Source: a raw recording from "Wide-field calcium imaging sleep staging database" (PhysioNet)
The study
A collection of widefield GCaMP recordings from 12 mice at 16.81 Hz, divided into 10 s epochs that the authors scored as wake, NREM sleep, REM sleep or artefact. It pairs cortex-wide calcium signals with sleep-wake staging.

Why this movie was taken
It is one minute of one recording of mouse Ms1, not chosen for what it shows. The minute was to hold a change of state if there was one; the authors scored all six 10 s epochs as awake. GCaMP reports calcium across the whole dorsal cortex; single cells are not resolved. One greyscale panel, front of the brain apparently up, black outside the brain. Mid-grey is baseline, white +0.8%, black -0.8%, with one contrast for the whole movie. There are 504 frames from 0 to 60 s, about 0.12 s apart, each the mean of 2 and enlarged 4-fold. The data are as the authors processed them. The whole-brain mean appears to have been removed, so shared slow waves are hidden and regions can look opposed. No stimulus is stated, GCaMP version and genotype are not given, and scale was not recorded.

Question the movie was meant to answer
How is the calcium signal, relative to baseline, distributed across the dorsal cortex, and does it change over this minute, and where?

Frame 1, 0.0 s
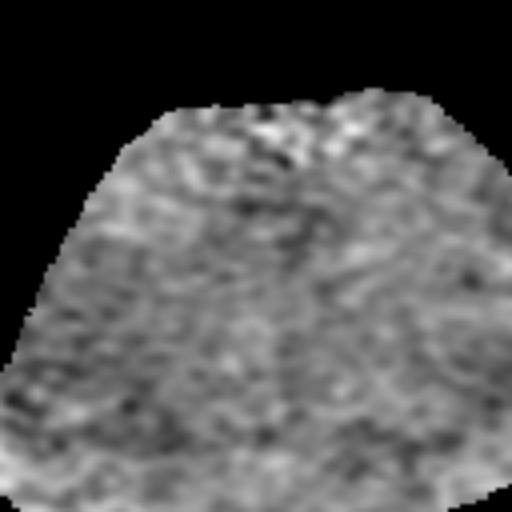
The mouse's dorsal cortex is seen here from above, with frontal and motor areas toward the front, somatosensory cortex at the sides, and retrosplenial and visual cortex behind. Neurons that fire let calcium in, and GCaMP brightens as it binds that calcium. Each point pools many cell bodies, dendrites and axons, so it reports local population activity, smoothed by the sensor's slow decay. In other work, the awake cortex shows shifting, often bilaterally matched activity, driven by thalamic and cortico-cortical input, callosal links, arousal and movement, whereas NREM brings large slow waves. This minute, scored awake throughout with no stimulus stated, probes that spontaneous regional activity.

At this moment no large area is strongly active relative to the rest: most of the cortex sits near baseline in a fine mottle, much of it probably noise. Calcium is modestly low in medial frontal cortex and in posterior patches on both sides, probably visual areas, while the hindmost rim is slightly raised. The strongest contrast, high and low spots side by side near the frontal midline, is too fine-grained to assign to cortical areas and could reflect vessels or motion. Because the whole-brain mean appears to have been removed, "low" means below the rest of the cortex, not necessarily silent.

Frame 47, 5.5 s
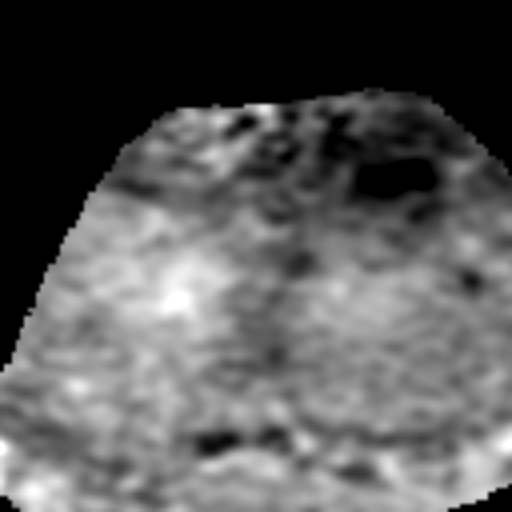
The awake cortex leaves its near-baseline state for a strong regional contrast: central cortex, probably sensorimotor, is now active relative to the rest while frontal cortex is low. Through the first 4.5 s, weaker patterns came and went, including a frontal low at 2.7 s and a partial reversal at 3.7 s with central cortex low. The present burst is far faster: sensorimotor calcium is near baseline at 5.4 s and about 0.5% above it at 5.5 s. It rises on both sides of the midline but is much stronger in one hemisphere, with a focus perhaps near limb somatosensory cortex. Thalamic and callosal input could recruit both sides.

At 5.4 s, just before the burst, the whole hind border flashes bright behind a dark midline bar for a single frame. So abrupt a change at a border looks like brain movement, so the burst may be the cortical response to a movement of the mouse, though behaviour is not shown. In the opposite hemisphere, a compact frontal patch falls past the display's lower limit. Mean removal can deepen such a low, but its abrupt edge makes motion or blood absorption plausible too. The branched dark line at the frontal midline at 2.7 s and the paired posterior midline spots look vascular, supporting the earlier caution about vessels.

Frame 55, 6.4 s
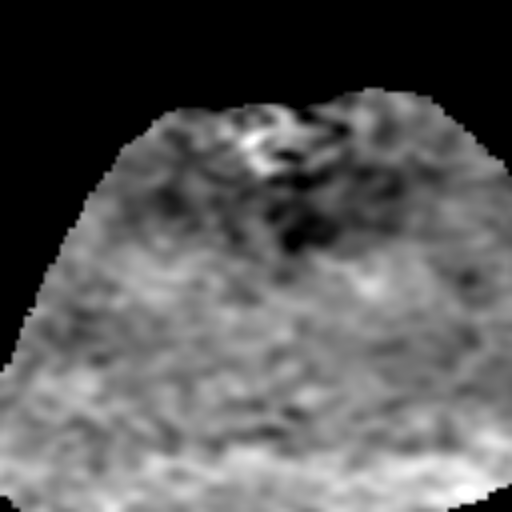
The sensorimotor burst peaks and collapses within a few tenths of a second. Calcium in the stronger hemisphere passes the display's upper limit at 5.6 s, and a weaker focus at the matching site across the midline peaks in the same frame, at a little under half the size. The strong side halves in about 0.25 s while the weaker side barely falls, so the two foci are equal by about 6.0 s. Both fade by 6.4 s, when the second side is perhaps slightly stronger. This smooth, mirrored pair favours neural activity over a surface artefact. In other work, passive forelimb movement activates contralateral forelimb somatosensory and primary motor cortex (PMC10097678), so feedback from a one-sided movement could produce such a lopsided burst, with callosal or shared thalamic input recruiting the other side. Any lag between sides is shorter than a frame, and the fast fall may owe something to filtering or mean removal as well as to the end of firing.

The compact lateral frontal low stays deep until about 6.0 s, then shallows and merges into a broader low that covers frontal cortex on both sides and is deepest medially at 6.3–6.4 s. Frontal neurons may be relatively quiet there, but its darkest core lies near the suspected midline vessel, so blood could contribute. The hindmost rim stays raised.

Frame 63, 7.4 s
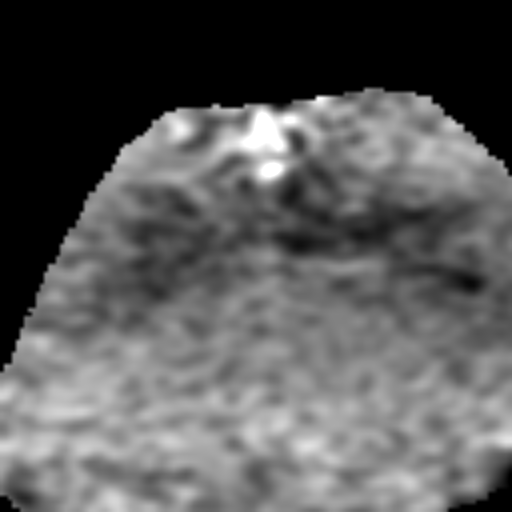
The frontal low outlasts the sensorimotor burst and spreads backward and sideways, so frontal and anterior sensorimotor populations now look relatively quiet. From 6.6 to 7.0 s it is deepest in medial frontal cortex of one hemisphere and stops abruptly at the midline, which stays near baseline. This lopsided spread off the midline makes the suspected vessel alone a poorer explanation than I suggested. By 7.3–7.4 s that core has shallowed into a band reaching laterally, while a weaker low in the other hemisphere extends into cortex that was mildly raised at 6.4 s. Reduced drive after the burst could produce this, but so could slower blood signals or mean removal.

The raised hindmost rim fades by about 6.9 s, leaving posterior cortex modestly and diffusely raised. At the extreme frontal midline, signal climbs past the display's upper limit; its compact, irregular shape beside dark spots suggests vessel or motion effects more than a cortical volley.

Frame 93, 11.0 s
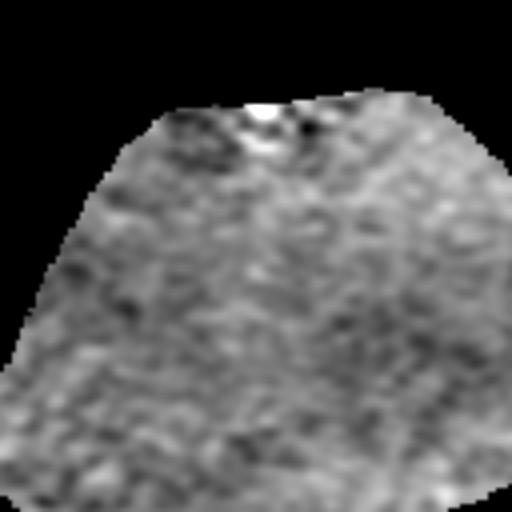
The frontal and anterior sensorimotor populations recover in two steps, and the cortex returns close to baseline with no second sensorimotor burst. The broad lateral low has mostly cleared by 8.0 s, but by 8.6 s a separate low forms across medial frontal cortex, probably secondary motor and cingulate areas. It straddles the midline, persists through 9.8 s, weakens at 10.4 s and is gone by 11.0 s. Medial frontal neurons may share reduced drive, but this low's slow course and branched texture at 9.2 s make blood a stronger candidate here than for the earlier one-sided low.

The hind border changes oppositely on the two sides: it falls around 8.0 s, mostly in one hemisphere and around the midline, and recovers there over about two seconds, while in the other hemisphere it rises to about +0.5% by 8.8 s and then subsides. By 11.0 s one hemisphere is mildly raised frontally and low in posterior somatosensory or parietal cortex, a weak contrast that mean removal could exaggerate. The extreme frontal midline repeatedly flips between high and low, supporting vessel or motion effects there.

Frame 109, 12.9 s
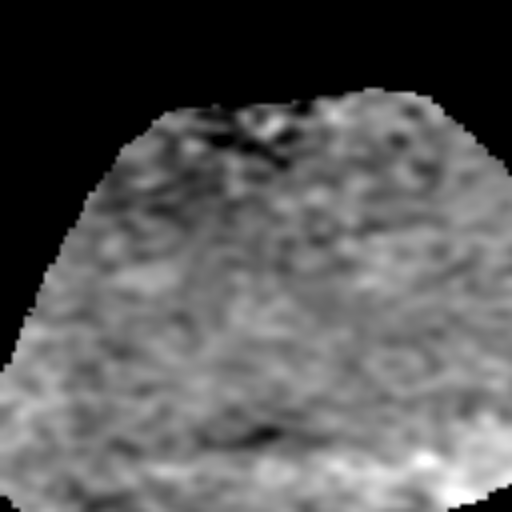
The contrast moves from front to back: one hemisphere's frontal populations lose their mild activity, and its posterior cortex becomes the most active region relative to the rest. The frontal rise persists to 11.6 s and fades at about 11.9 s. A lateral low in the opposite hemisphere, probably in somatosensory cortex, is clearest at 11.6 s and also clears by 11.9 s. The posterior rise, already faint at 11.0 s, strengthens by 12.3 s and holds through 12.9 s, probably over visual cortex. Spontaneous thalamic or cortico-cortical drive could sustain it, although its brightest part hugs the mask edge, where motion matters.

At 12.3 s a thin branched low follows the frontal midline, probably a vessel. By 12.5 s a broader low crosses anterior motor cortex in both hemispheres, then mostly breaks up by 12.9 s, leaving one lateral frontal side low. Blood probably contributes alongside any neural quieting. The posterior midline dark streak stays in place, as a vessel would. No sensorimotor burst returns.

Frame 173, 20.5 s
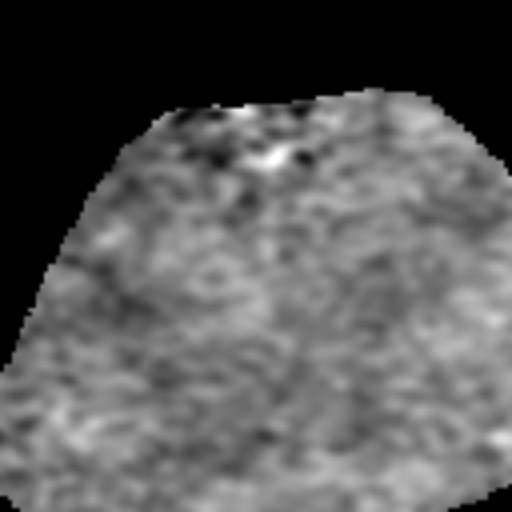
One hemisphere's hind border, perhaps including visual cortex, stays raised relative to the rest for most of this interval, at about +0.4 to +0.5% until 17.4 s. It then sags to about half that until 18.6 s, returns to about +0.5%, and falls close to baseline by 20.5 s. A weaker rise of about +0.2% reaches cortex ahead of the border, especially from 13 to 15.7 s. This outlasts the earlier sensorimotor burst by far, so a single volley is unlikely. Repeated thalamocortical drive could maintain the part ahead of the border. The strip itself is less secure: in another awake recording of this mouse the same strip averages below baseline, so blood, brain position or an edge effect probably sets much of its level. The opposite posterior cortex shows only a weak lateral rise, with a low nearer the midline at 14.2 s.

Frontal populations show weaker, shifting lows: near the midline at 14.2 s, lateral in one hemisphere around 15 s, medial at 16.7 s, and largely cleared by 18.0 s. The posterior midline streak deepens at 14.2 and 19.2 s without moving, consistent with changing blood in a fixed vessel. No sensorimotor burst occurs.

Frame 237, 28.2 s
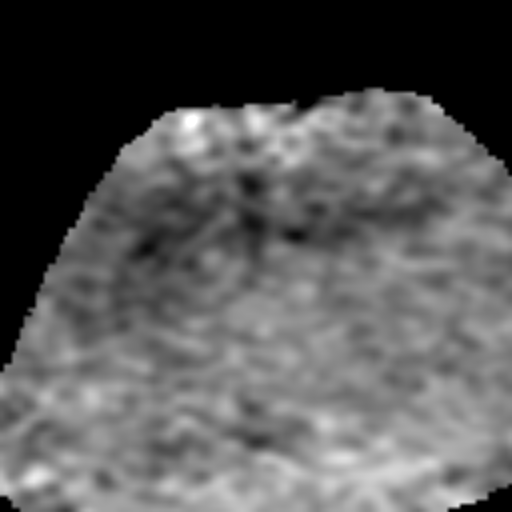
Frontal populations swing from relatively quiet to active and back, in both hemispheres. They are mildly low at 21.8 s, near baseline at 23.0 s, then rise together to a peak of about +0.4 to +0.5% at 24.1 s while central and much of posterior cortex falls below the rest. That broad, bilateral rise suggests motor areas recruited together, probably by shared thalamic, callosal or arousal-linked drive, although mean removal may exaggerate the opposing low. It has mostly faded by 25.0 s, and a milder rise follows in both lateral frontal areas from about 26.0 to 27.2 s. During it a medial frontal low forms at the midline; this lasts over a second and has a dark branched core, favouring a blood contribution. By 28.2 s the low covers both frontal sides, and the lateral parts fall quickly enough for neurons to have become quieter there.

The hind-border rise in one hemisphere is back by 21.1 s, nearly vanishes at the 24.1–24.5 s frontal peak, and returns past the display limit by 25.0 s. At 25.6 s it forms a sharp strip behind a lengthened dark streak, a pairing that motion or blood at the cortex's hind border could produce, so a visual-cortex reading of this rim is insecure. No sensorimotor burst occurs.

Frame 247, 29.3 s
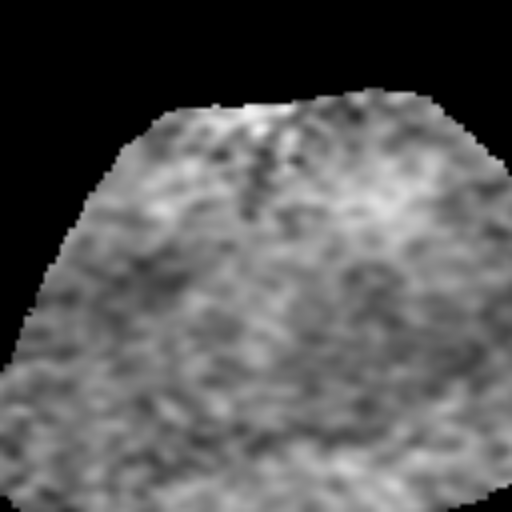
Frontal populations flip from relatively quiet to active within about half a second, and sensorimotor cortex goes the other way. The frontal low largely clears from one hemisphere by 28.4 s but lingers in the other, where it sits farther back by 28.5 s. Central cortex then falls below the rest on both sides in a single frame, by 28.75 s, as frontal calcium rises. The rise is bilateral by 29.0 s, stronger in the hemisphere that cleared first, and still present at 29.3 s. In the lingering hemisphere the low seems to slide backward, which could be a travelling change in excitability. In the other hemisphere the central low simply appears behind the frontal rise, so separate areas changing in turn, or a seesaw sharpened by mean removal, fit as well.

The same frontal-up, central-down arrangement appeared at 24.3 s, so it may be a recurring network state driven by shared thalamic or callosal input. The lateral parts of the 28.2 s low clear faster than blood usually changes, so neural quieting probably contributed there; motion remains possible. The posterior rise peaks around 28.3–28.6 s, then weakens.

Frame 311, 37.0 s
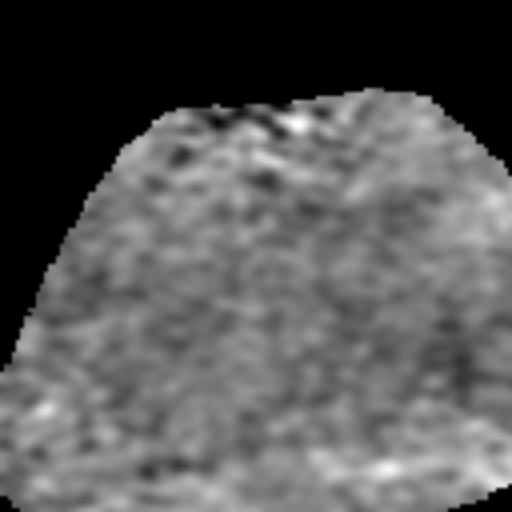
The awake cortex returns repeatedly to a frontal-active, central-quiet arrangement, but the leading hemisphere changes. Frontal calcium peaks at about +0.5% near 29.8 s in the hemisphere that led at 29.3 s and is still raised there at 30.7 s, with sensorimotor cortex low on both sides. By 31.8 s it has faded and a low band crosses that hemisphere's anterior motor cortex. At 32.3–32.7 s the other hemisphere's frontal cortex rises almost as strongly, with sensorimotor cortex low on both sides at first. Over the next half second the rise moves backward in that hemisphere, so its sensorimotor cortex is active by 32.9 s; contrast is weak by 33.2 s. Frontal drive may pass to sensorimotor neurons through cortico-cortical connections, or thalamic input may reach the two in turn.

At 34.5 s medial central and posterior cortex is mildly raised, with a lateral low in the first hemisphere. Frontal populations on both sides are active again at 35.7 s, strongest in the first hemisphere, and fade by 36.4 s. These repeats strengthen the idea of recurring network states, probably driven by shared thalamic, callosal or arousal-linked input, but a single fixed pattern does not fit. The hind rim also brightens at 35.7 s, unlike its weakening at 24.3 s, so it is not consistently tied to the frontal state, and edge motion remains possible. The frontal midline's dark segments vary independently of the broad rises, as a vessel's might.

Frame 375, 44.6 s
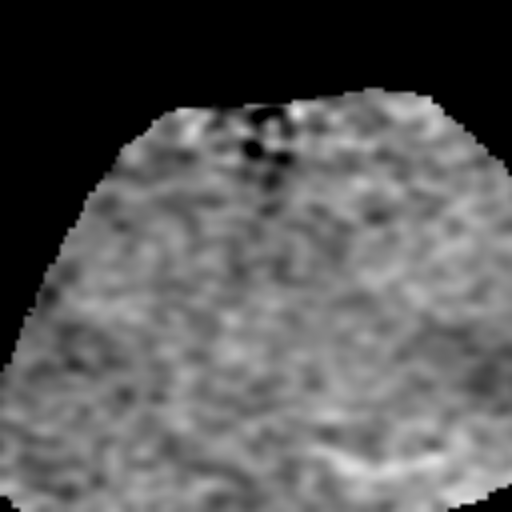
The awake cortex twice re-enters a frontal-active arrangement led by one hemisphere, and the second bout gives way to a brief sensorimotor burst in the other. Frontal calcium rises to about +0.45% at 39.1 s, almost entirely on one side, and is fading by 39.7 s. At 40.8 s medial frontal populations are low on both sides of the midline while medial central and posterior cortex is mildly raised. From about 42 to 43.8 s a broad rise fills frontal, probably motor, cortex; it crosses the midline but is much stronger in the same hemisphere, while central cortex is low, mainly on the other side. At 44.0 s that low sensorimotor area turns active within one frame, to about +0.35%, with a weaker rise across the midline, and fades within about 0.3 s. Its focus matches that of the 5.6 s burst, so the same population was probably recruited, perhaps by a limb movement or thalamic volley. No flash of the hind border precedes this one, which makes motion a poorer explanation.

The alternation supports recurring network states fed by shared thalamic or callosal drive, with mean removal deepening the lows. A low near the posterior midline accompanies both frontal rises but is already present at 38.3 s; retrosplenial neurons may be quieter there, or venous blood may be changing. The hind strip nearly vanishes at 40.8 s and is a thin, curved band at 44.6 s, favouring a vessel or edge effect over visual-cortex activity. The thin line along the frontal midline at 42.1 s is probably a vessel.

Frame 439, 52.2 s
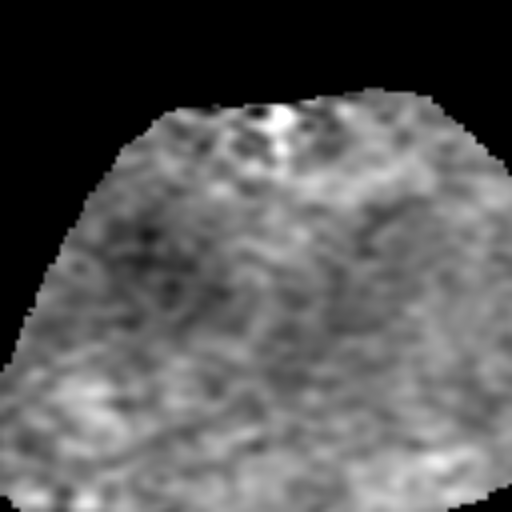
The awake cortex returns to its frontal-active, central-quiet arrangement, but the most active frontal population changes. Calcium rises mildly in both frontal areas at 45.9 s, and by 47.1 s is strongest laterally in one hemisphere, while a low band crosses sensorimotor cortex on both sides. That contrast weakens through 49.7 s. Both frontal areas are raised again at 50.2–50.7 s, and at 50.9 s a broad rise lies farther back, in medial motor cortex across the midline. Neighbouring motor networks may be recruited in turn by thalamic or callosal input, so a single recurring network state is probably too simple.

The other hemisphere's frontal cortex then falls from about +0.25% to -0.35% by 51.6 s, on that side only. Within about 0.3 s the low has moved back into the same hemisphere's sensorimotor cortex, where it persists at 52.2 s as frontal calcium recovers. This order fits a wave of reduced excitability or of withdrawn drive passing from motor to somatosensory areas, though areas switching in turn would look similar. By 52.2 s the medial rise has largely faded, leaving a frontal band in the first hemisphere, with posterior lateral cortex raised behind the sensorimotor low; mean removal or blood could contribute. The hind strip gives way to broader patches at 48.4–49.7 s, so visual activity remains possible alongside edge effects.

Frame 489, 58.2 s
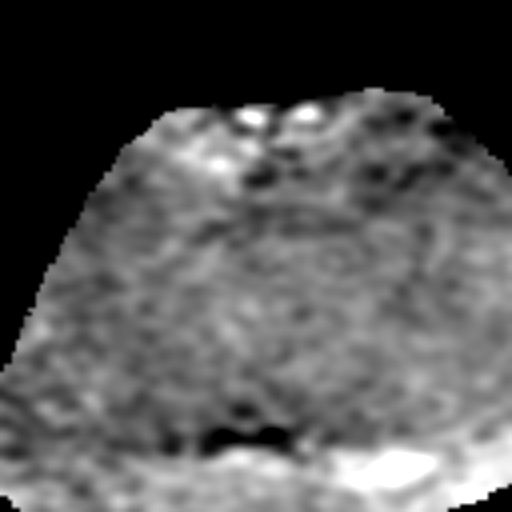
The awake cortex recovers from its one-sided sensorimotor low, twice re-engages frontal populations in both hemispheres, then ends with its strongest contrasts at the front and hind borders. The low deepens to about -0.4% at 52.5 s while frontal calcium rises, and by 52.8–53.1 s both frontal areas are equally active with central cortex low on both sides. This has faded by 53.4 s; the low lies more laterally at 53.2 s and has mostly cleared by 54.3 s. From about 55.5 to 56.4 s frontal, probably motor, calcium rises again across the midline while posterior midline cortex is low; by 57.1 s frontal cortex is low, so each bout lasted a second or less. Shared thalamic or callosal drive could produce them, as before.

From 57.0 to 58.2 s the hind strip passes the display limit, mainly on one side, and by 58.2 s a sharp black bar appears just in front of it at the midline. Lateral frontal cortex on the strip's side drops in the same frame, and compact high and low spots flank the frontal midline, while central cortex stays near baseline. Such paired extremes at both borders suggest brain movement or blood in the large sinuses, perhaps as the mouse moved; the bar, hind flash and one-sided frontal low also accompanied the 5.5 s burst. The hind strip may even lie partly behind cortex, further weakening a visual-cortex reading.

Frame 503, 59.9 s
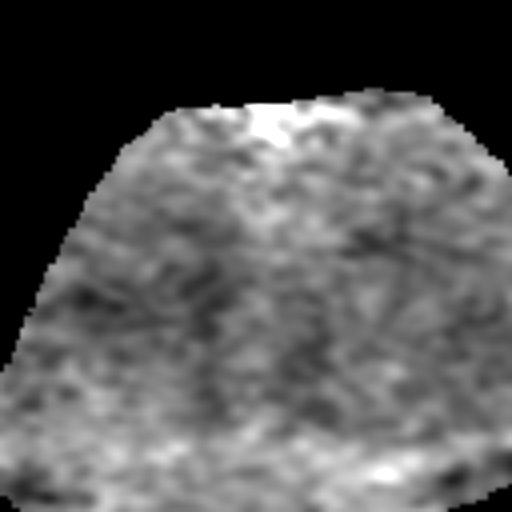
The sensorimotor populations burst again, then the cortex swings to a frontal-active, central-quiet pattern. At 58.3 s the hind strip and the midline bar in front of it reach their extremes, with lateral frontal cortex low on the strip's side. About a quarter second later, at 58.6–58.7 s, sensorimotor calcium jumps to about +0.4% in the opposite hemisphere and half that at the mirrored site, fading by about 59.0–59.2 s. The foci, the lopsidedness and the low frontal cortex on the weaker side all repeat the 5.6 s burst, at roughly half its strength. A border disturbance again comes first, so the likeliest reading is that the mouse moved and limb feedback, through thalamus, drove somatosensory and motor cortex; behaviour is not recorded. Part of the frontal low could be motion or blood rather than quiet neurons.

The bar shrinks in place and is nearly gone by 59.3 s, while the hind strip weakens, then rebrightens at 59.5–59.6 s. The hemisphere opposite the strip also shows a rise of about +0.27% in posterior cortex well ahead of the border at 59.5–59.8 s, so visual activity remains plausible there. By 59.9 s medial frontal calcium is up and central cortex low in both hemispheres, with mean removal sharpening the opposition. The compact bright frontal midline spot at 59.6 s suggests vessel or motion.

Over this minute, calcium shifts repeatedly between frontal, sensorimotor and posterior cortex, with brief sensorimotor bursts but no evident lasting change of state.

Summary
Cortical neurons take in calcium when they fire, and GCaMP reports this as regional population activity relative to the rest of the dorsal cortex. In other work, thalamic, callosal, movement- and arousal-linked inputs shape such activity in awake mice; none is measured here.

This awake cortex began near baseline. At 5.5–5.8 s, sensorimotor populations burst in one hemisphere, with a weaker mirrored focus in the other, and both faded by 6.4 s. Weaker bursts returned at the same place at 44.0 s and, with the mirrored focus, at 58.6 s. A frontal low followed the first burst and mostly cleared by 8.0 s; a second, medial frontal low lasted until about 10.4 s.

Frontal populations were active while central cortex was generally low around 24.2, 29.7, 32.5, 35.7, 39.1, 43.3, 47.1, 53.0, 56.1 and 59.9 s, with frontal lows between, as at 28.2 s. The leading hemisphere and frontal site varied. Shared inputs probably recruit these networks, but blood, motion and mean removal also shape the contrasts.

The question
The movie answers this partly. Relative calcium is uneven and changes repeatedly, in frontal-motor, sensorimotor and posterior cortex, often in both hemispheres but with unequal strength. Most changes last from a few tenths of a second to about two seconds. The strongest cortical one is the 5.6 s burst, about +0.7% averaged over its focus. Frontal and central cortex tend to vary oppositely, and one hemisphere's hind border stays raised for most of the minute.

I saw no lasting change of state, in keeping with the all-awake scoring. However, mean removal hides shared activity, area names are inferred, and the border signals are suspect.

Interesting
1. The sensorimotor bursts at 5.6 and 58.6 s were lopsided in the same direction and followed an abrupt hind-border and midline disturbance by about a quarter second, with frontal cortex low on the weaker side. Another awake recording of this mouse shows the same sequence. Movement feedback reaching cortex is the likeliest cause; callosal or thalamic input may recruit the weaker side. I am confident of the events, moderately of the sequence, not of the cause. Limb video with motion estimates, then callosal silencing, would test this.

2. Activity sometimes moved from frontal to sensorimotor cortex within about half a second in one hemisphere: a rise at 32.4–32.9 s and lows at 28.2–28.7 and 51.6–51.9 s. This could be a travelling excitability change or areas switching in turn. Over the whole minute such a delay is only weakly evident, and frontal-central opposition is partly imposed by mean removal. Reanalysis without mean removal, with pupil and whisker tracking, would help.

3. One hemisphere's hind border averaged about +0.3%, highest at 12–24 s and after 56 s. The same strip averages below baseline in two other recordings of this mouse, so sustained visual activity is an unlikely sole cause. A weaker rise ahead of it at 13–16 s may be neural. Haemodynamic-reference imaging, motion estimates and visual-area mapping could separate the explanations.

